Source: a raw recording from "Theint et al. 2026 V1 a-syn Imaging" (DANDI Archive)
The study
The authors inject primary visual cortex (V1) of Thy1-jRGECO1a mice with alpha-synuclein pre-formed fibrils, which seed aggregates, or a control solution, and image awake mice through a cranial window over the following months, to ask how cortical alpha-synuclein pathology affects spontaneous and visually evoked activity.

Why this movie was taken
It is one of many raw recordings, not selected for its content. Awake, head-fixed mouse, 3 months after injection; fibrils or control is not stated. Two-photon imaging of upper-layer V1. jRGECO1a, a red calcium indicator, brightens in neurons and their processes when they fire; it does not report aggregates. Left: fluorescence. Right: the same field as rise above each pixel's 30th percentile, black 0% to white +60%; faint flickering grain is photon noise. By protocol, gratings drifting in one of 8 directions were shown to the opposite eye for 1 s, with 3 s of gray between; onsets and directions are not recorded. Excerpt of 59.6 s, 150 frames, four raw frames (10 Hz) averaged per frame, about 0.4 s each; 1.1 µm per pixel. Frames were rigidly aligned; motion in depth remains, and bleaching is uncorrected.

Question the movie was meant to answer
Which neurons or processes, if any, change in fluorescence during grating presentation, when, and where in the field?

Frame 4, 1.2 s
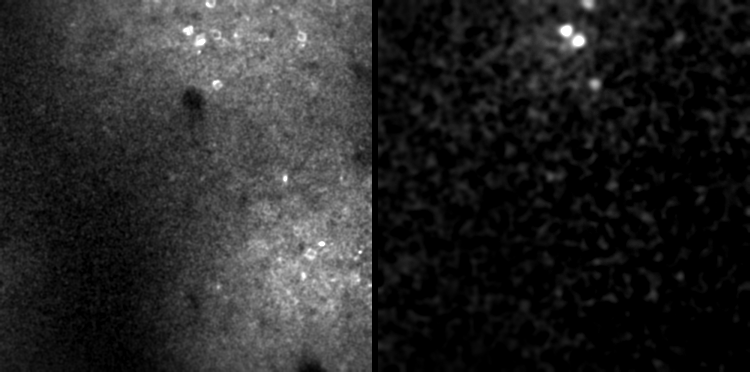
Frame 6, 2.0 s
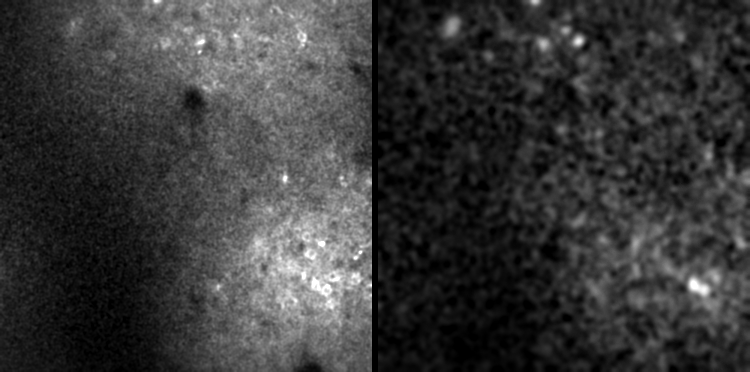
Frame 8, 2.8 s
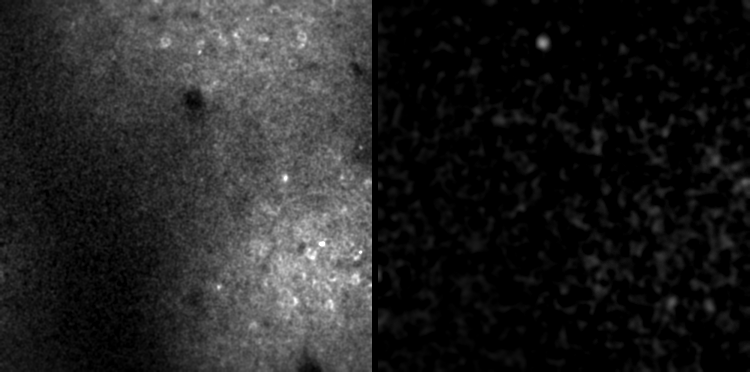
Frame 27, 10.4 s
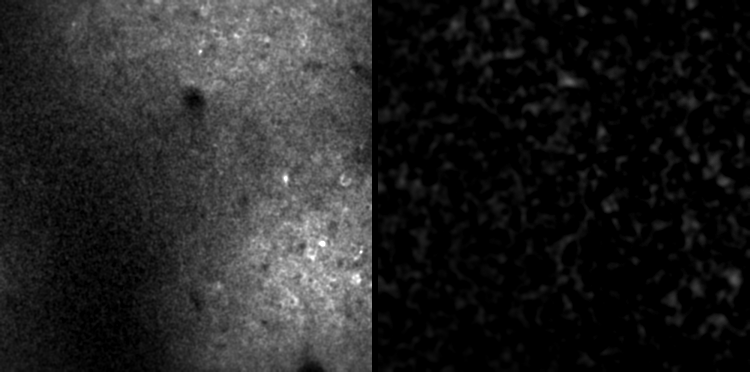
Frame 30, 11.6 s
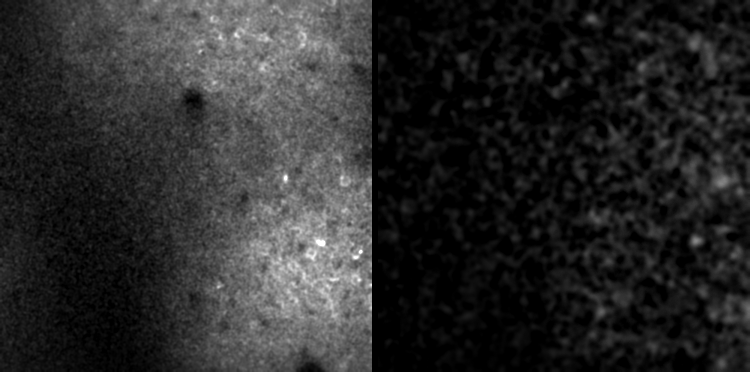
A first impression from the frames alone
Several neurons repeat 32 s apart, the time needed to show eight directions once. Seen in the frames and notes: the leading soma of the near-vessel pair fires at 0.8 and 32.8 s. The soma beyond the vessel fires at 20.4 and 52.4 s. One denser-group soma is bright at 23.6 and again at 55.2-56.0 s. The vessel-rim soma is raised at 25.2 and weakly at 57.2 s. Eight directions at 4 s each take 32 s, so a fixed or partly repeated direction order would bring each neuron's preferred grating back at this interval. This is an inference made after seeing the data. The 4 s locking already restricts intervals to multiples of about 4 s, and other bouts lack a partner: 12.8 and 16.8 s in the first soma, 44.0 s in the second, 51.6 s in the third. If real, direction preference could be partly recovered without the stimulus log.

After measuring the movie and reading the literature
Visual neurons hint at a repeating 32-second grating sequence
While mice watched moving stripes, the pattern of active visual cells tended to return after 32 seconds, clearly in one recording and more weakly in two others including this one, as expected if the eight stripe directions were shown in a repeating order.

Neurons in visual cortex prefer certain directions of motion. If eight directions are shown in the same order, one every 4 s, each neuron's favourite returns after 32 s. The first reader saw four cells fire twice about 32 s apart and guessed this, warning that the idea came after the data.

The limits come first. The decisive test, the stimulus log or the full 150 s recordings, cannot be run here. This excerpt holds fewer than two sequences. In it a count of strong events shows no excess at 32 s (8 of 63, p 0.34), matching late cycles to early ones is not significant once all windows are allowed for (p 0.21), and 44 s is as strong as 32 s when every frame is used.

The reader's four pairs are all real, but all four cells fire at other times too, so they decide nothing by themselves. I therefore compared the pattern over 150 automatically chosen sites between cycles. Here, cycles 32 s apart are the most alike in windows around the response (+0.086 at best, other lags at most +0.054). This survives correction for trying ten windows (p 0.003). In the single window it also survives dropping sites near the named cells and regressing out image shift, sharpness and brightness.

The other movies played no part in forming the idea. Mouse 899 is clear: all seven late cycles best match the cycle 32 s before, and 32 s is the top lag in nine of ten windows. Mouse 306 is modest (p 0.024). The same mouse at 5 months is not significant (p 0.09). So three of four grating movies support the repeat, one of them strongly. Neither of two recordings in darkness is significant, though one comes near (p 0.075) and has motion bouts about 33 s apart that fooled the event count.

What is seen is a pattern of activity that returns after 32 s. That direction is what returns, and that the order was fixed, are inferred. Mouse 899 also shows a 16 s peak, as opposite directions four trials apart would give, but this movie and mouse 306 lack it. Averaging and alignment have no 32 s clock and are unlikely to make this; short excerpting makes it hard to prove.

The preprint could not be opened and the record is silent on order. Showing gratings in a repeating order is ordinary practice, as in PMC8397766. This is a useful property of the dataset, not new biology.

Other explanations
1. Chance among 4 s-locked bouts, chosen after the fact. For: unpartnered bouts, null event test (p 0.34), corrected template test null (p 0.21), 44 s as strong. Against: corrected lag test p 0.003, still present without the named cells, and replication in 2 of 3 other grating movies. About 14% for this movie; about 1% for mouse 899.
2. A new random order in each block of eight. Predicts nothing special at 32 s. Against: 7 of 7 in mouse 899. It remains possible for the 5-month session, whose result is not significant. About 3% for this movie.
3. Motion or behavioural state recurring by coincidence. For: motion at 35.6-40.8 s here; motion bouts at 0.4-2.4 and 33.6-35.6 s in the mouse 933 dark movie gave a false positive in the event test (9 of 48, p 0.012) and a near miss in the lag test (p 0.075). Against: in this movie sharpness and shift do not recur at 32 s (autocorrelation -0.47, -0.05) and regression keeps the effect. About 3% as sole cause.
4. Processing. Four-frame averaging, alignment, trimming and smoothing have no 32 s clock, and I used the left panel, so the 30th-percentile baseline of the right panel is not involved. My high-pass filter pushes short lags down but does not favour lag 8 over 7 or 9. Excerpting matters more: 59.6 s holds under two sequences, so only seven cycle pairs test the lag. Under 1% as cause, but it limits power.

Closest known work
PMC8397766 (opened) is nearest: two-photon mouse V1, all 12 grating directions 'presented in order', 8 repeats. Same: a fixed repeating grating sequence. Different: the order is known. What is left as new is only that a 32 s repeat shows in unlogged public recordings.
PMC9981605 (opened): rotating versus random grating sequences in mouse V1, with responses changed by expectation. Same: order matters. Different: order designed and known.
PMC6181368 (opened): Thy1-jRGECO1a mice, V1 cells tuned to 8 drifting directions. Same indicator and tuning. Different: anaesthetised; the passages I read do not treat order.
PMC8643497 (not opened): cortical circuits after alpha-synuclein seeding; disease context only.

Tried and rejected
- First pass chose the window from site activity. In this movie that picked 2.4 s, near motion, and showed no lag-8 effect (r -0.12).
- Second pass used windows near the global response. For the 5-month and dark movies the window was simply copied from the main movie (0.4 s), not their own phase. The 4/7 against 0/7 contrast of a check therefore overstated the case; a check replaces it.
- At each movie's own window, template hits were 3/6 (main), 1/6 (306), 5/6 (899), 1/6 (598 at 5 months), 2/6 and 0/6 (dark).
- Thresholded events at lag 8: main 8/63 (p 0.34), 306 29/114 (p 0.016), 899 51/128 (p below 1/2000), 598 at 5 months 6/77 (p 0.09), dark 9/48 (p 0.012, motion) and 3/74 (p 0.85).
- Non-site pixels as a negative control: no lag-8 peak in main (-0.007, third highest not distinct), but +0.124 in mouse 899, so there the signal is also in neuropil or missed cells.
- Aligning direction order between movies: uninformative.

